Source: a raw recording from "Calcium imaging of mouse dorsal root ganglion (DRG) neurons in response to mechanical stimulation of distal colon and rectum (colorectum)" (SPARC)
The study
Mouse colorectum, spinal nerves and DRGs (T12 to S1) are kept alive ex vivo, still connected, in 32–34°C Krebs solution. The colorectum is distended, sheared by fluid flow, then perfused with chemicals, to characterise the sensitivity of its afferents and locate their cell bodies.

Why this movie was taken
It is one of many recordings across animals, ganglia and stimuli, not chosen for its content, so it may be uneventful. T12 ganglion, female, 20.1 weeks, zymosan group. The file name indicates mucosal shear (20–30 ml/min in the record); onset times are not recorded. VGLUT2 sensory neurons express GCaMP6f (brighter when calcium rises); only a small share of a ganglion's neurons serve the colon. Widefield. Top: fluorescence, reduced in size. Bottom: same field, aligned, local rise over baseline relative to surroundings (black none, white 4%), lightly smoothed; it hides field-wide changes, and movement, focus shifts or debris can light it up. Rings or crescents there during shifts are probably dust. 175 frames, 0–34.8 s as supplied, one in 12 kept, so brief events can be missed; the record's frame rate and pixel size do not fit this file. Scale unknown.

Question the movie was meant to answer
Do any neurons in this ganglion change calcium during the recording with colorectal shear, and if so which and when?

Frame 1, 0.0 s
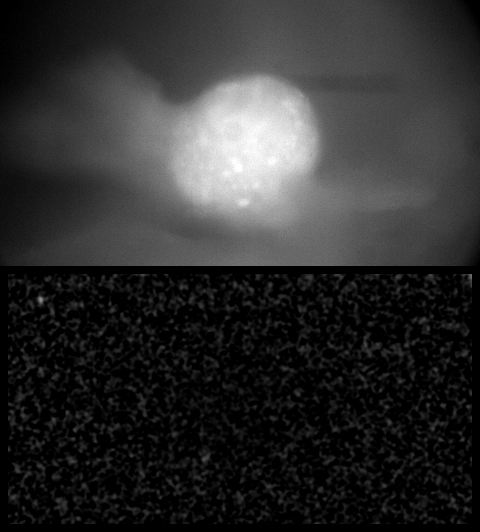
This dorsal root ganglion holds the cell bodies of sensory neurons whose axons split, one branch running out to peripheral tissue such as the colorectum and the other toward the spinal cord. Its packed, GCaMP6f-expressing VGLUT2 neurons make it the brightest structure here, with dimmer tissue extending from both sides, probably nerve or root.

When shear deforms an afferent ending in the colonic mucosa, mechanically gated channels can depolarise it. Spikes then travel to the soma, where voltage-gated calcium channels open and GCaMP6f brightens, typically rising within a fraction of a second and decaying more slowly. The experiment asks which somata receive such spikes. At T12, colonic afferents would run mainly in the splanchnic pathway and be few; zymosan treatment may have sensitised some.

At this moment the ganglion looks quiet. Several somata toward its lower margin stand out as bright, but steady brightness may reflect more indicator, higher resting calcium or better focus, so it does not show firing. The change map is mostly noise: its clearest speck lies outside the ganglion and so is unlikely to be a neuron, while a fainter one near the ganglion's lower margin barely exceeds the noise. Whether shear has begun is unknown.

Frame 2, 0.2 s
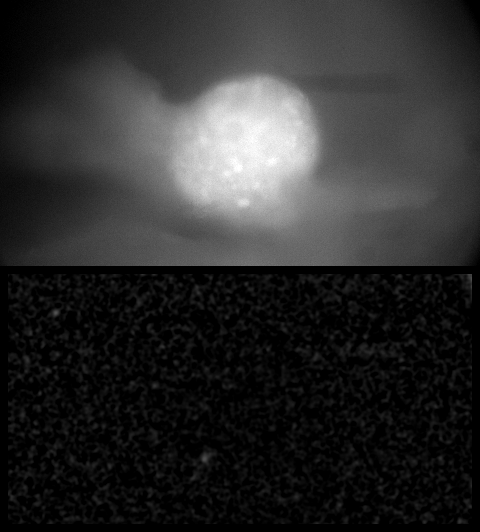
The ganglion stays essentially quiet over this fifth of a second, and no soma shows a clear calcium rise that could be tied to colorectal shear. The bright somata toward the lower margin keep their pattern and give no matching signal on the change map, which fits steady indicator brightness rather than a new burst of spikes.

The faint spot at the ganglion's lower left margin is still in the same place and is easier to pick out because the surrounding noise has dropped. Its persistence makes it a better candidate for a real soma than my first note suggested. It may hold slightly raised calcium from ongoing or earlier firing, but at roughly 1% or less it could also come from a small focus difference at the ganglion's edge. It was already present in the first frame, so no onset was caught.

The speck outside the ganglion has shifted position, which suggests drifting debris rather than a cell.

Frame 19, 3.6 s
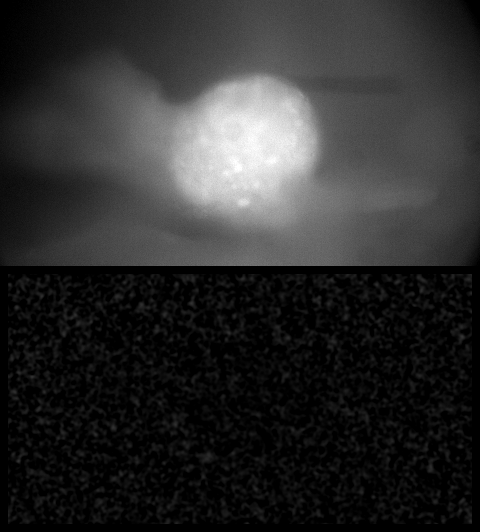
No neuron in the ganglion shows a convincing calcium rise over these 3.4 s, so there is still no sign of shear-driven spikes reaching a soma. The bright neurons toward the lower margin hold their pattern with no matching signal on the change map, again fitting stable indicator brightness.

The one candidate, at the lower left margin, fades from about 0.2 to 2.0 s and then hovers faintly near noise. A soma clearing calcium after earlier spikes could fade over this time, as GCaMP6f signals typically decay within about a second or two. However, a faint streak beside the dark band outside the ganglion weakens and partly returns over much the same period, and that band shifts slightly. Small tissue or focus movement is therefore at least as likely, and the spot's persistence, which I earlier took as favouring a real soma, is weaker evidence than I suggested.

Quiet neurons could mean that shear has not begun, or that few cells here serve the stimulated mucosa.

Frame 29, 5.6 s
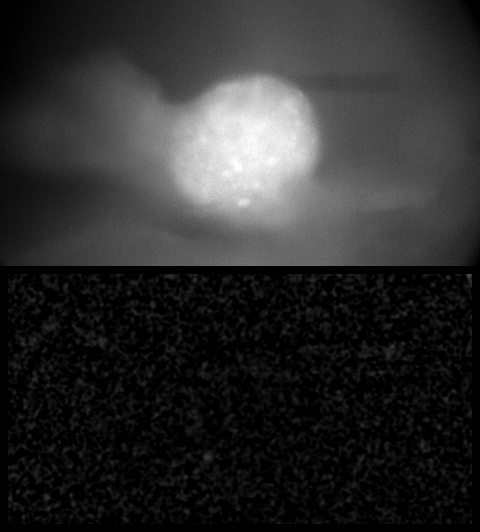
The ganglion's neurons still show no convincing shear-evoked calcium rise. The bright somata near the lower margin keep their places and relative brightness, without matching signals on the change map.

The candidate at the lower left margin brightens slightly at 4.0–4.2 s, sinks to about half by 4.6–4.8 s without disappearing, and recovers by 5.4–5.6 s. A neuron firing occasional spikes could produce such small, slow swings, because each rise would decay only partly before the next spikes arrive. Movement is a real competitor, however: the ganglion shifts slightly at 4.4–4.6 s, by well under 1% of its width, and stays displaced until about 5.6 s, perhaps pushed by the flowing bath or by tension from the attached gut. A fainter patch lies beside the spot at 4.0 s, and a streak returns along the dark band outside the ganglion near 5.4 s. The spot does not step with the displacement, so neither a weakly active cell nor an edge effect can be excluded.

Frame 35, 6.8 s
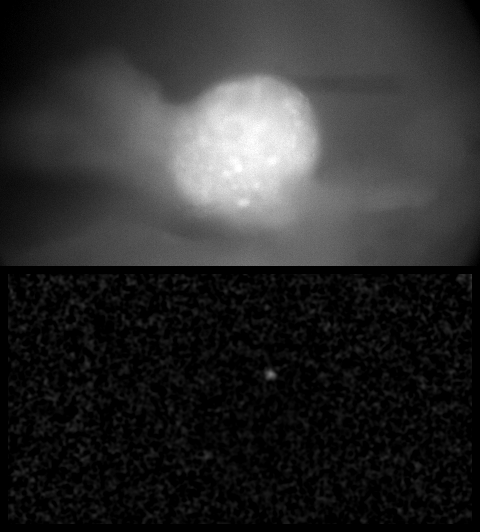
One neuron in the upper middle of the ganglion is now probably raising its calcium, the first convincing candidate in this recording. A faint signal there at 6.0–6.4 s barely clears the noise, then strengthens at 6.6 s and again at 6.8 s to roughly 2%, still climbing. It is compact, plausibly one soma, and its neighbours stay dark. The streak along the dark band outside the ganglion does not brighten with it, so tissue sway is a weaker explanation here than for the earlier flicker.

A stepwise climb suggests several spikes, each adding calcium through voltage-gated channels before the last has cleared. Out-of-focus light from surrounding neurons probably dilutes the true rise, which would explain why the soma is hard to see in raw fluorescence. Shear on its colonic ending could drive this, but so could spontaneous firing, since stimulus onset is unknown.

The lower left candidate keeps flickering near noise, and the bright lower somata remain steady.

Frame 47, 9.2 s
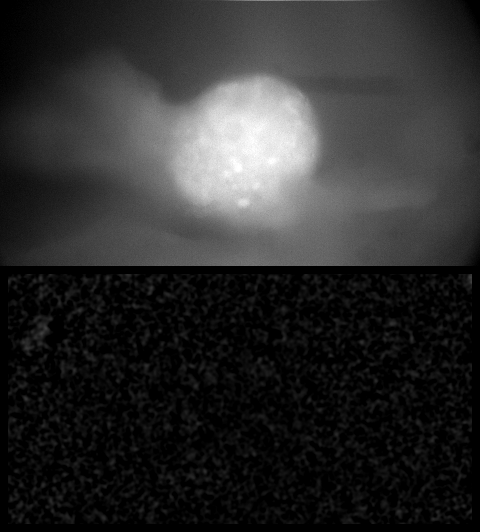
The neuron in the upper middle of the ganglion completes a brief calcium transient. Its signal peaks at 7.0–7.2 s, falls to about half by 7.6 s and to a quarter by 8.2–8.4 s, then leaves a faint tail that lasts until about 9.4 s. A rise lasting about a second, followed by a roughly exponential fall with a time constant near 0.8 s and confined to one compact spot, fits a short burst of spikes: calcium channels close when firing stops, pumps and buffers clear the calcium, and the sensor dims. In DRG somata imaged in vivo, a single spike decays with a time constant of about 0.7 s (PMC5898788, with the slower GCaMP6s), so the fall here suggests that firing stopped soon after the peak. The ganglion jitters slightly between 6.4 and 8.0 s, but the signal rises and falls smoothly through it, so movement is an unlikely source.

If shear drove it, the ending may adapt quickly or the stimulus may have been brief; spontaneous firing remains possible.

No other soma follows. The lower left candidate stays weakly raised until about 8.2 s and then disappears into noise. By 9.2 s, a patch paired with a dark area appears far outside the ganglion, pointing to movement there rather than neuronal activity.

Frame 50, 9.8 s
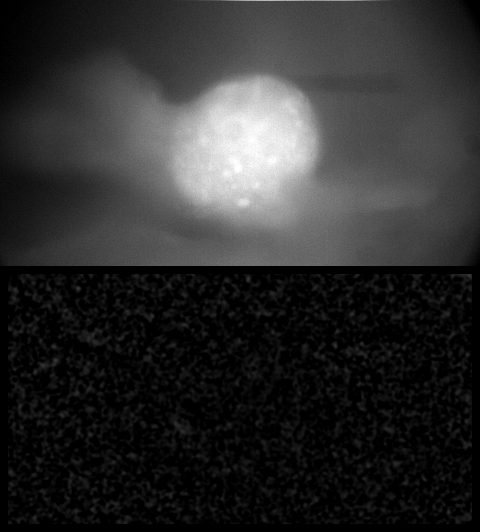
The ganglion's neurons remain quiet, with no soma showing a convincing calcium rise over this 0.6 s. The upper-middle neuron that produced the earlier transient settles to background, so no second burst is detectable there. If that burst was driven by shear, its ending is not sustaining enough firing to be seen, but one transient with no known stimulus onset cannot distinguish adaptation from an isolated spontaneous burst.

A faint, diffuse patch appears at the ganglion's left margin at 9.6 s and persists weakly at 9.8 s. It lies several soma widths up along that margin from the lower-left candidate seen earlier, so it is not the same source. A few spikes in an out-of-focus soma could do this, but the patch is broader than the compact upper-middle signal and barely exceeds noise, which makes a small disturbance of this poorly focused margin at least as likely. The patch far outside the ganglion fades by 9.6 s and another faint one appears elsewhere at 9.8 s, which fits movement rather than firing.

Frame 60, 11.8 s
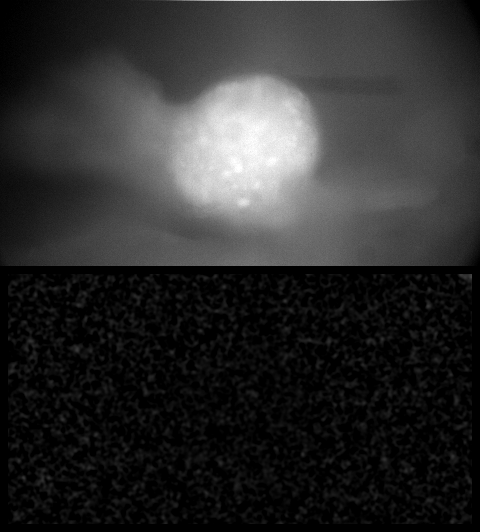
A soma near the ganglion's lower margin, just right of the brightest lower cell, may begin to raise its calcium slightly during these 2 s. Its faint compact signal emerges after 10.2 s, reaches only about 0.6% at 10.8–11.0 s and is lost by 11.4–11.6 s. A few spikes could do this, but it barely clears the noise. No other soma shows a rise. The upper-middle neuron stays at background, so if colorectal shear is continuing it is not driving enough firing there to be detected, and the bright lower somata again show no matching signal.

The diffuse patch at the left margin fades by about 10.6 s and returns very faintly at 11.2–11.4 s. It never rises clearly above noise, so it remains a weak candidate, with sway of a poorly focused edge as likely as firing.

The paired bright and dark patch far outside the ganglion changes position and then fades, fitting movement or dust rather than neuronal calcium.

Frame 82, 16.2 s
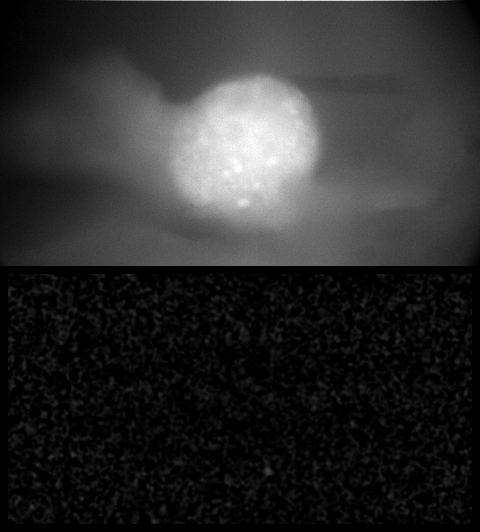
A neuron at the ganglion's right margin probably fires a short burst during this interval. Its calcium begins to rise by 14.2 s, peaks near 14.6 s at about 2%, falls to less than half by 15.2–15.4 s, and fades into noise by about 16.4 s. Spikes opening calcium channels, followed by clearance once firing stops, would give this sharp rise and slower fall, with a time constant near 0.9 s. The spot is compact and soma-like, its neighbours stay dark, and the ganglion is steady as it rises, which argues against sway or a passing particle.

The soma near the lower margin, just right of the brightest lower cell, is now clearly active. It brightens to about 1% at 12.0–12.6 s, more weakly at 13.2–13.6 s, and returns in the same place from 15.6 s onward, as a cell firing intermittent short bursts would.

The upper-middle neuron stays silent. Separate cells active at different times do not show a synchronous response to shear onset, so spontaneous firing remains as plausible as mucosal drive.

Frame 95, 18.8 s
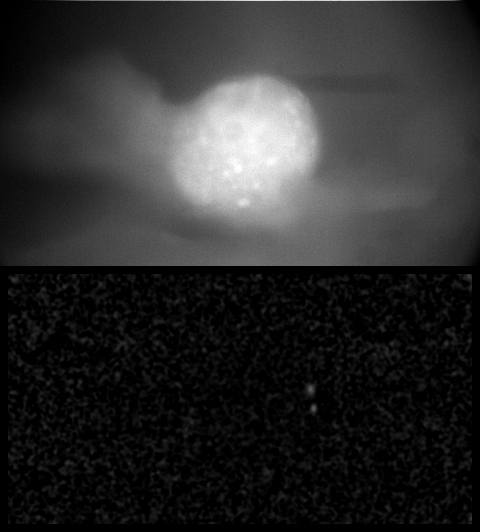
Two neighbouring somata at the ganglion's right margin probably raise their calcium in sequence. The lower one, in the same place as the neuron that fired around 14.6 s, rises from 17.2 s, peaks near 17.8 s at about 1.8% and is already declining slowly from 18.0 s. The upper one gives a small rise at 17.6 s, dips at 18.0 s, then climbs to about 1.3% by 18.6–18.8 s while the lower one falls. Opposite trends in cells only about one and a half to two soma widths apart suggest separate spike trains. The ganglion's own displacement is negligible here, so a shift of this bright edge is an unlikely common cause.

The candidate near the lower margin now looks more like a real soma: it stays raised at about 1% from 16.0 to 18.6 s, with a dip at 17.0 s, and is nearly gone by 18.8–19.0 s. Repeated small bursts, each arriving before the last calcium has cleared, would do this.

Three cells overlap near 17.6–18.6 s, which could reflect shear recruiting afferents at different latencies. Without a stimulus time, overlapping spontaneous firing fits equally well. The upper-middle neuron stays silent.

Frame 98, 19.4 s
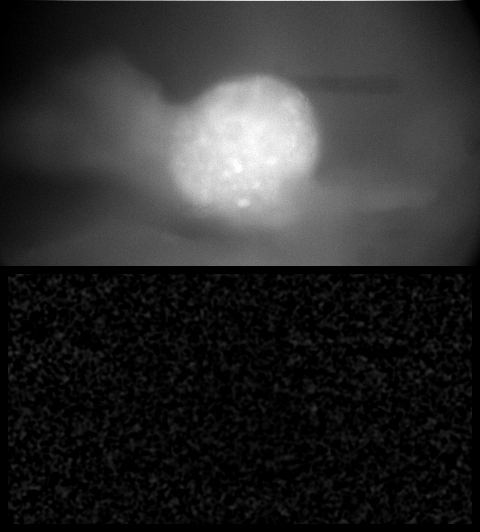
The two active somata at the ganglion's right margin dim over this half second, but not as one. The lower one continues the slow fall it began near 18.0 s, with a time constant of about 1.2 s, so it had already lost part of its signal before this interval. The upper one was still near its peak at 18.8 s and drops to less than half by 19.2 s, with a slight upturn at 19.4 s. Calcium extrusion and buffering after firing stops would dim the sensor in each, and both rates are within reach of a sensory soma: in DRG neurons in vivo a single-spike signal decays with a time constant near 0.7 s (PMC5898788, with GCaMP6s). A streak returns weakly along the dark band outside the ganglion at 19.4 s, so some movement is present there, but the ganglion itself barely moves.

The lower-margin soma also clears to background and no other soma lights up. The overlapping activity was thus brief, with no sustained discharge detectable, so a response to continuing mucosal shear remains unproven.

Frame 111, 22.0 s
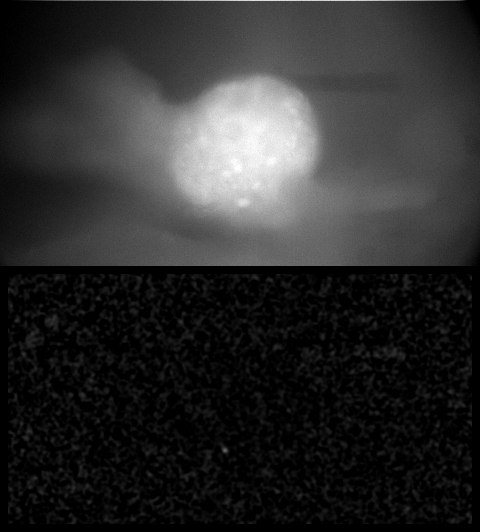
A soma in the lower part of the ganglion, just beneath the bright cluster, probably raises its calcium and keeps it raised: its compact signal is absent at 20.2 s, clear by 20.8 s, peaks near 21.0 s at about 1.5% and then settles to a plateau roughly a quarter lower that still holds at 22.0 s. An initial peak and a lower plateau fit a brisk opening burst followed by slower firing that replaces calcium about as fast as pumps clear it. The bright somata beside it show no matching signal and the ganglion hardly moves, arguing against a general shift. Its source is smaller than the others, about two-thirds of their diameter, so it may be a small, sharply focused neuron, though a particle is not excluded.

At the right margin, the upper soma brightens again, peaking near 20.0 s and nearly gone by 20.8 s, while the lower one keeps fading. One rising as the other falls is what two separately firing cells would do, and a sway of that edge would not easily produce it.

By 22.0 s, the streak by the dark band and patches far outside show renewed movement, but the lower soma lit up first. Its onset follows the right-margin peak rather than matching it, so shear drive remains unproven.

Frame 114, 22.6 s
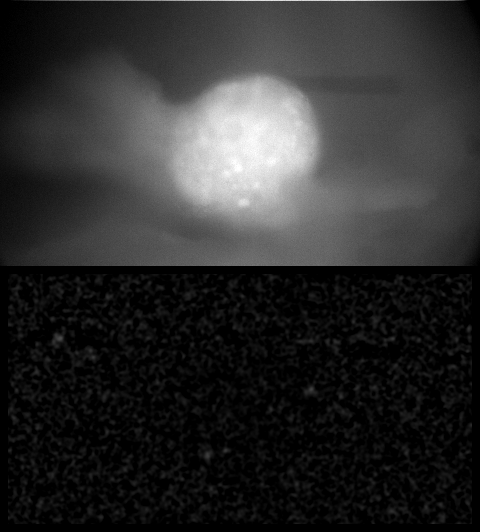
The soma beneath the bright cluster is probably clearing its calcium: its signal holds at 22.2 s, weakens at 22.4 s and is about half its plateau by 22.6 s. After nearly 2 s of raised calcium, this would fit firing that slows or stops and lets pumps and buffers catch up.

As it fades, the lower-left candidate from the start of the recording reappears in its original place, faint at 22.2 s and holding at 22.4 and 22.6 s. Its return to the same spot suggests a fixed source, perhaps a weakly firing soma, though it stays below 1%. The upper of the two right-margin somata also brightens again at 22.4–22.6 s, its third small rise, without the lower one joining.

Patches far from the ganglion drift and a streak shows at the dark band, so the surroundings are moving a little, but the ganglion itself shifts negligibly. That makes tissue sway a weak explanation for signals in the cells that were active before. The new rises are small, however, and nothing here ties them to colorectal shear.

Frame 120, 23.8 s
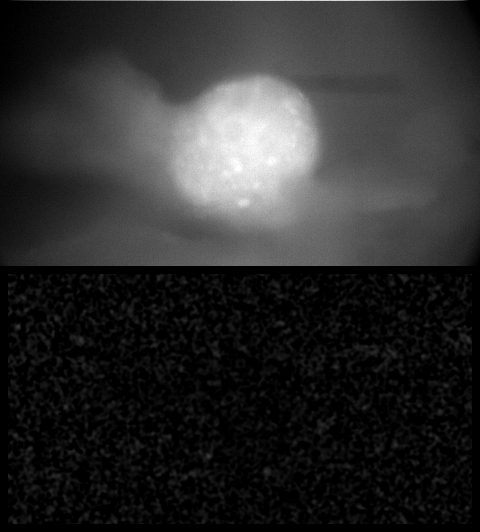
The soma near the lower margin, just right of the brightest lower cell, probably raises its calcium again. Its compact signal is near noise at 22.8 s, emerges at 23.0 s, reaches about 1% at 23.2–23.6 s and falls to about half by 23.8 s. It is in the place active at 16–18 s, which strengthens the case for one neuron firing repeated short bursts. The fall is brisk but within the range expected of calcium clearance in a DRG soma.

The soma beneath the bright cluster finishes clearing: its remnant lasts to about 23.2 s and is near noise by 23.6 s. The upper right-margin soma also fades by about 23.2 s. The lower-left source dips at 23.0–23.2 s and is faintly back at 23.6–23.8 s, still too weak to count as an active cell.

Intermittent bursts in one cell could be ongoing spontaneous activity as easily as a response to mucosal shear.

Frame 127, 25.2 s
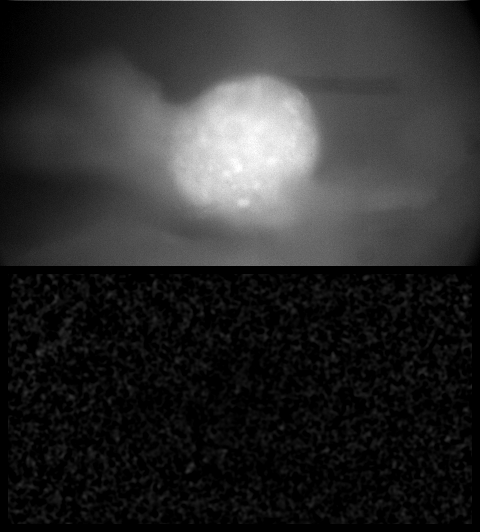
The soma just right of the brightest lower cell probably raises its calcium again: its remnant brightens at 24.2–24.4 s in the same place, is weak by 24.6–24.8 s and is lost in noise by 25.0 s. The 23.8–24.0 s low therefore looks like a dip between rises rather than the end of activity. This fits one neuron firing a few spikes at a time.

The lower-left candidate stays weakly raised through 24.8 s at about half a percent and fades a little by 25.2 s. At 25.2 s, a faint spot lies farther out along that margin, too far away to be the same soma unless the tissue had shifted visibly, which it had not. A second source is possible there, but it sits at the steep edge of the ganglion, where even a small movement changes brightness, and patchy signal appears far outside at the same time. No group of neurons brightens together, leaving a shear response unproven.

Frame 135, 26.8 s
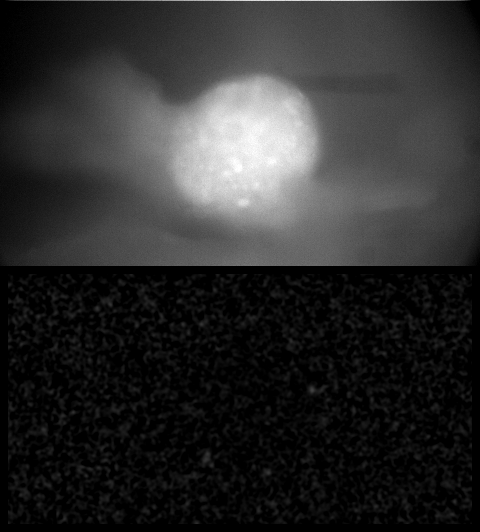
The upper soma at the ganglion's right margin probably builds up calcium slowly: it is raised by 25.4 s, holds near 0.5% through 26.2 s and reaches about 0.9% by 26.8 s, in the place active at 18–20 s. A gradual climb suggests low-rate spikes arriving before earlier calcium has cleared. The repeatedly active soma near the lower margin returns weakly at 26.6–26.8 s, and the lower-left source stays near 0.5%.

The ganglion also shifts slightly at 26.0–26.6 s, and at 26.0–26.4 s the spot farther out along the lower-left margin and a streak at the dark band flare together. Movement is therefore the better explanation for that outer spot. The right-margin rise began before the shift and is several times larger than so small a displacement would produce at that site, which favours a cell. The lower-left source remains uncertain.

Two or three weak signals overlap here, but they differ in onset and size, so this is not yet evidence of recruitment by mucosal shear.

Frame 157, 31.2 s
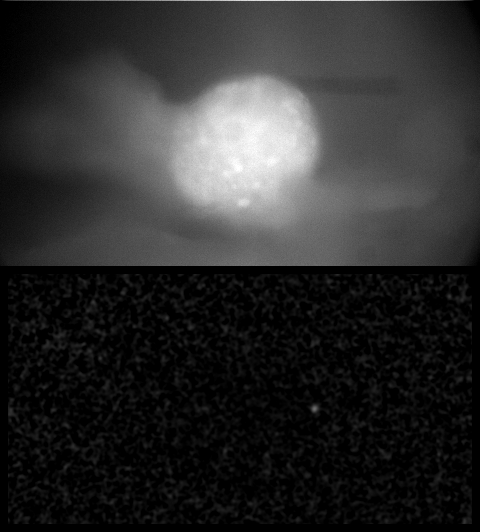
Three separate neurons overlap near 30.6–31.0 s, though only weakly. The lower right-margin soma, in the place that fired at 14.6 and 17.8 s, rises from about 30.4 s and peaks at 31.2 s near 1.4%. The soma beneath the bright cluster rises from 30.2 s to about 0.8% and eases back by 31.2 s. The soma near the lower margin flickers at 30.0–30.2 s and again at 30.8–31.0 s. Short, unequal bursts of spikes could do this, and the ganglion is steady, so movement is an unlikely common cause.

Earlier, the signals present at 26.8 s end separately: the upper right-margin soma peaks at 27.0 s and decays over about a second, the lower-margin soma drops by 27.4 s, and the lower-left source lingers to about 28.4 s. Different time courses favour independent cells over a shared focus change. The lower-margin soma then fires a clear burst by itself, from 28.4 to 29.2 s and peaking at 28.8 s near 1.2%.

The brief overlap suggests some coincident activity, but the cells differ in onset and duration, so it does not amount to a group response to mucosal shear.

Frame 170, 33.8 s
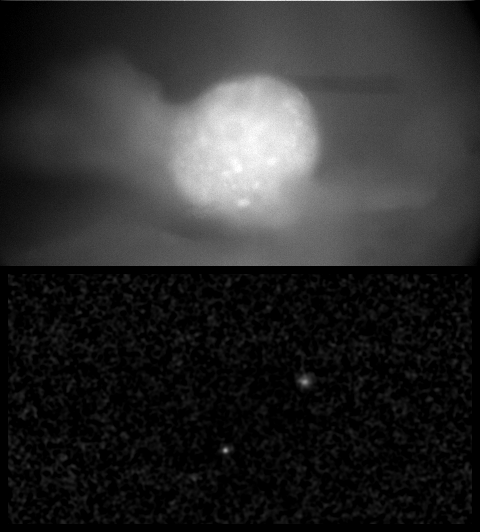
Two neurons far apart in the ganglion are building up calcium together, the most sustained activity so far. One, just inside the upper right margin, is barely detectable at 32.0 s, clear by 32.2–32.4 s, and climbs to nearly 2% by 33.2–33.8 s. Its dim halo would fit light from an active soma scattering in the tissue. The other, beneath the bright cluster, stays low at 31.8–32.8 s and then rises steeply from 33.0 s to about 2% at 33.6 s; it is the soma active around 20.8–22.4 s. Such climbs suggest spikes arriving faster than calcium can be cleared.

The neuron right of the brightest lower cell fires its largest burst, visible from 31.4 to 32.6 s, peaking near 2% at 32.0 s and gone by 33.0 s. The lower right-margin soma fades by about 32.2 s and flickers weakly at 33.0–33.4 s.

This overlap makes recruitment by shear somewhat more plausible. The ganglion neither shifts nor sharpens measurably, so refocusing is an unlikely cause, but the two main onsets are about a second apart and stimulus timing remains unknown.

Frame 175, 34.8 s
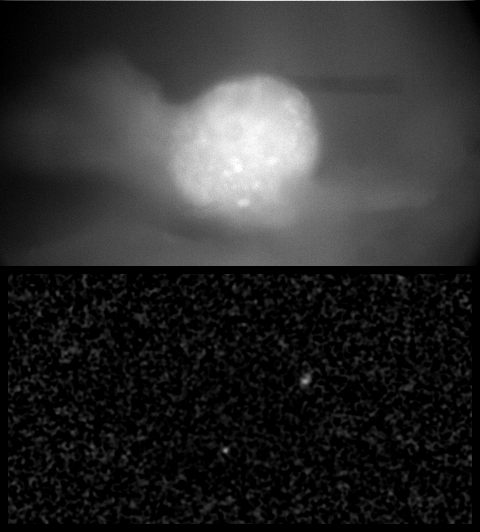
The two neurons that began building up calcium from 32–33 s hold it raised to the end of the recording. The upper-right neuron stays level near 2%. The one beneath the bright cluster dips by about a fifth at 34.0–34.4 s and recovers by 34.6 s, as a brief slowing of its firing would allow. Such plateaus suggest that continued spikes bring calcium in about as fast as pumps remove it. No new soma joins clearly; the lower right-margin cell shows only a faint flicker near 34.4 s.

No displacement or change of sharpness accompanies these signals, and null areas of the ganglion stay dark, so movement or refocusing is an unlikely explanation.

These are the best candidates for sustained firing in this movie, alongside the shorter bursts seen earlier in a few other cells. Two neurons active together could be mucosal afferents responding to shear, but without onset times, spontaneous firing remains possible, and the recording ends before their recovery.

